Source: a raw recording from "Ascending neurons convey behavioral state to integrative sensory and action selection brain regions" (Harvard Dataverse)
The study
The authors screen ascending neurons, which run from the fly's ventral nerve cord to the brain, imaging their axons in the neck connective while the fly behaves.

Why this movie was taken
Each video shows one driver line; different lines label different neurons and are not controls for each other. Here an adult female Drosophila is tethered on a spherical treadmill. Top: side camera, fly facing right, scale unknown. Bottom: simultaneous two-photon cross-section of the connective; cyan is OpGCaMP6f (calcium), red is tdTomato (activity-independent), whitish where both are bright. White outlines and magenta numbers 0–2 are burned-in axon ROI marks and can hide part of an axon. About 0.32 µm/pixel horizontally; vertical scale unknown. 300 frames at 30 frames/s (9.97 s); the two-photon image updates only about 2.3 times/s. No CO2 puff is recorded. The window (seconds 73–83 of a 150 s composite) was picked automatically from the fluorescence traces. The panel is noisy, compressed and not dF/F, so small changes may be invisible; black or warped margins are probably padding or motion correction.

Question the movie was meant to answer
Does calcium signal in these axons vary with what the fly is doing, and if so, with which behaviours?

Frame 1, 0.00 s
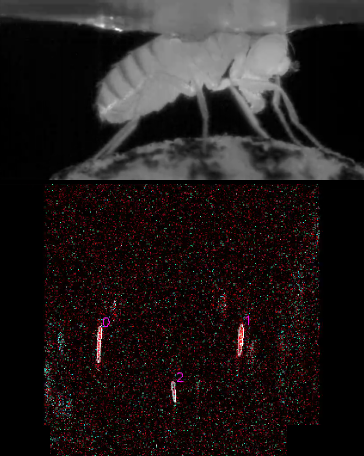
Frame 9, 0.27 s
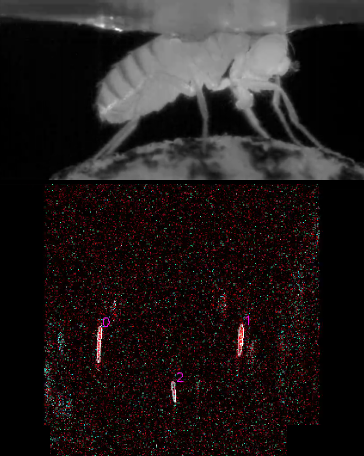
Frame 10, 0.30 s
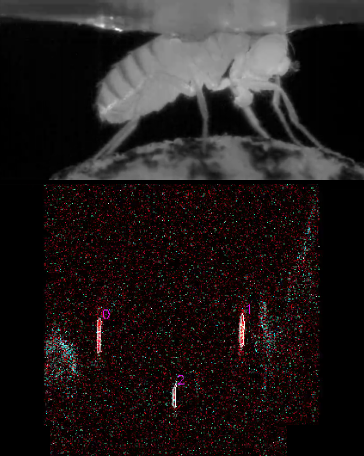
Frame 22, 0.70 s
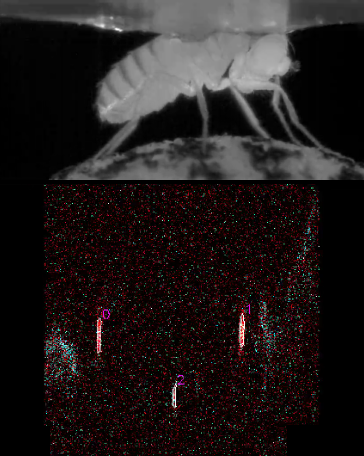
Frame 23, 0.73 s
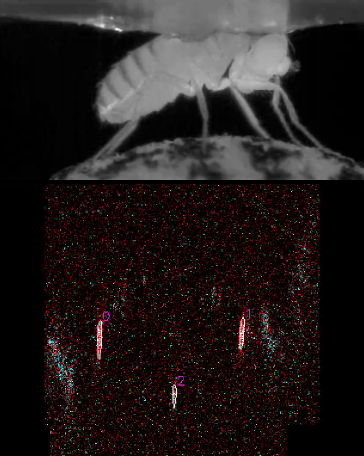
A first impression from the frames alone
Both axons may carry a graded leg-activity signal with low, middle and high levels. Seen, from ratios in the notes: about 0.6-0.7 during standing and early proboscis movement, about 0.8-0.9 in both foreleg-free bouts, and about 0.95-1.0 during strong turning. The two foreleg bouts, about 5 s apart, fall in a similar middle range, so they conflict less than the summary says. Inference: the axons may report how many legs are moving, total leg effort or general vigour, rather than only stepping against no stepping. GCaMP decay from the preceding turn could place the foreleg bouts in the middle range without any foreleg drive.

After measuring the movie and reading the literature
Fly neck axons brighten with leg movement
In one fly, two nerve fibres running from the nerve cord to the brain became brighter when the legs began to move and stayed above their early resting level in two spells when only the front legs moved, which fits what the authors report for this type of neuron; a three-step "effort" scale is not shown.

The three-level leg-effort claim does not survive in its strong form. The middle level also occurs when the legs are still: the second foreleg bout (0.85 / 0.78 in ROIs 0 / 1) cannot be told from the preceding leg-still proboscis extension (0.82 / 0.75), and the first bout (0.89 / 0.84) cannot be told from walking (0.92 / 0.94). The high level is compressed by display clipping, and within six walking updates the two axons relate to ball motion with opposite, non-significant signs. The decisive test, foreleg rubbing after long rest, is not in this excerpt.

The broad change is real. In standing the ratio is about 0.62 in both axons, including during early proboscis movement; it reaches 0.86-0.90 in the image starting at frame 75, when forelegs and ball start moving. All 6 foreleg-only updates exceed the highest standing update in both axons. ROI 2 does not follow, and axon height does not track the ratio once movement has begun.

Is the foreleg-only signal just leftover calcium from stepping? The first reader placed a turn before both bouts. In fact initial stepping (frames 76-103) precedes the first, and about one second of quiet plus a posture shift precedes the second. A rear-leg model fitted without the foreleg-only updates under-predicts them in 6 of 6 for ROI 0 at every time constant up to 2 s. For ROI 1 it does so in 6, 5, 5 and 4 of 6 as decay slows, with almost no mean excess at 2 s. When standing is left out, a foreleg term remains for ROI 0 at time constants up to 0.8 s but not for ROI 1. Foreleg drive is therefore likely for ROI 0 and uncertain for ROI 1.

Stepping probably adds something: a walk-on term improves the fit, and forelegs, measured away from the ball, move no less in the bouts than in walking. That leaves room for a stepping component, but not for a shown code of effort or number of legs. Cause and mechanism (sensory feedback, motor copy, arousal) are untested.

The source already says that foreleg ascending neurons are active in walking, pushing and grooming, and overlap with R70H06; its epoch analysis discards 0.7 s to limit carry-over, and it plots mean activity per behaviour in a figure I could not see. The four other movies are different lines, so replication is 0 of 0 possible. The excerpt was chosen for its fluorescence, one fly only.

Verdict: a known foreleg-linked signal; the graded code is unproven.

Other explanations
1) Stepping plus slow decay of calcium, no foreleg drive: about 25%, higher for ROI 1 than ROI 0. For: ROI 1 shows no foreleg term after frame 75; both axons stay intermediate with the legs still; tau 2 s nearly predicts ROI 1 in the bouts (excess 0.009). Against: fits are better with tau 0.3-0.8 s, and ROI 0 exceeds rear-only prediction in 6 of 6 updates at every tau tried.
2) Graded leg-effort, leg-number or vigour code: about 15%. For: a walk-on term adds to foreleg-on (ROI 0 p = 0.008; ROI 1 p < 0.0001; tau 0.5). In a ball-free image region forelegs move no less in the bouts (0.62, 0.70) than in walking (0.43), so stronger foreleg motion alone does not explain walk > foreleg-only. Against: no consistent grading inside walking; bout 1 not below walking; leg-still epoch already intermediate; clipping. Leg number and load never varied independently.
3) Long-lasting arousal or baseline shift after movement begins (not leg-specific): about 15%, overlapping with 1. For: both axons never return to 0.62 after frame 75. Against: foreleg term for ROI 0 after 75.
4) Axial motion or display artefact: about 5%. For: axon height correlates with ratio (rho -0.58, -0.48). Against: not after movement starts (-0.10, 0.03); tdTomato normalises; ROI 2 does not follow.
5) Proboscis drive: below 5%. Early proboscis movement (frames 5, 35, 45) leaves the ratio at about 0.6. Probabilities overlap.

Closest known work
PMC10076225 (opened; source, nearest): R70H06 said to overlap with SS42740 foreleg ANs, active in walking, pushing and grooming. Same: activity in foreleg-only behaviour and walking. Left as new: at most an unproven relative ordering and a difference between the two axons in one 10 s excerpt. The in-depth data are for SS42740, not R70H06.
PMC6197219 (opened): connective imaging in behaving flies, moonwalker ascending/descending and A1 neurons; searching for R70H06 gave no hit. Same method, different cells.
PMC9411199 (opened): pan-neuronal connective imaging; no R70H06 hit. Different question.
PMC6395010 (abstract only, not opened): global brain activity rises with walking but not grooming; different level of observation.

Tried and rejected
Ratio including outlines and background: same broad ordering but contaminated by white outlines; central columns used instead. Aligning images to the 13 preceding frames fits worse (best foreleg R2 0.58 against 0.82 for ROI 0); alignment was thus chosen by fit. My first foreleg region included some ball; it suggested that forelegs move more in walking (0.68 against 0.54-0.59), which the ball-free region reverses (0.43 against 0.62-0.70), so I dropped that argument. Dropping the two transition updates keeps the foreleg term at short tau in both axons (regression p at most 0.003 at tau 0.3-0.8; ROI 1 shift p 0.03-0.11, clean region). Could the processing have produced the finding? The excerpt was picked automatically from fluorescence, so it favours large changes and an unusual still-then-move order; 8-bit clipping compresses the top; holding each image about 0.43 s and averaging held frames limits timing but does not create the rise; compression and motion correction could add small differences of the size separating bout 2 from its neighbours. p-values use 17-22 autocorrelated points and several models: descriptive only. Not done: joint tracking, raw traces, dF/F.

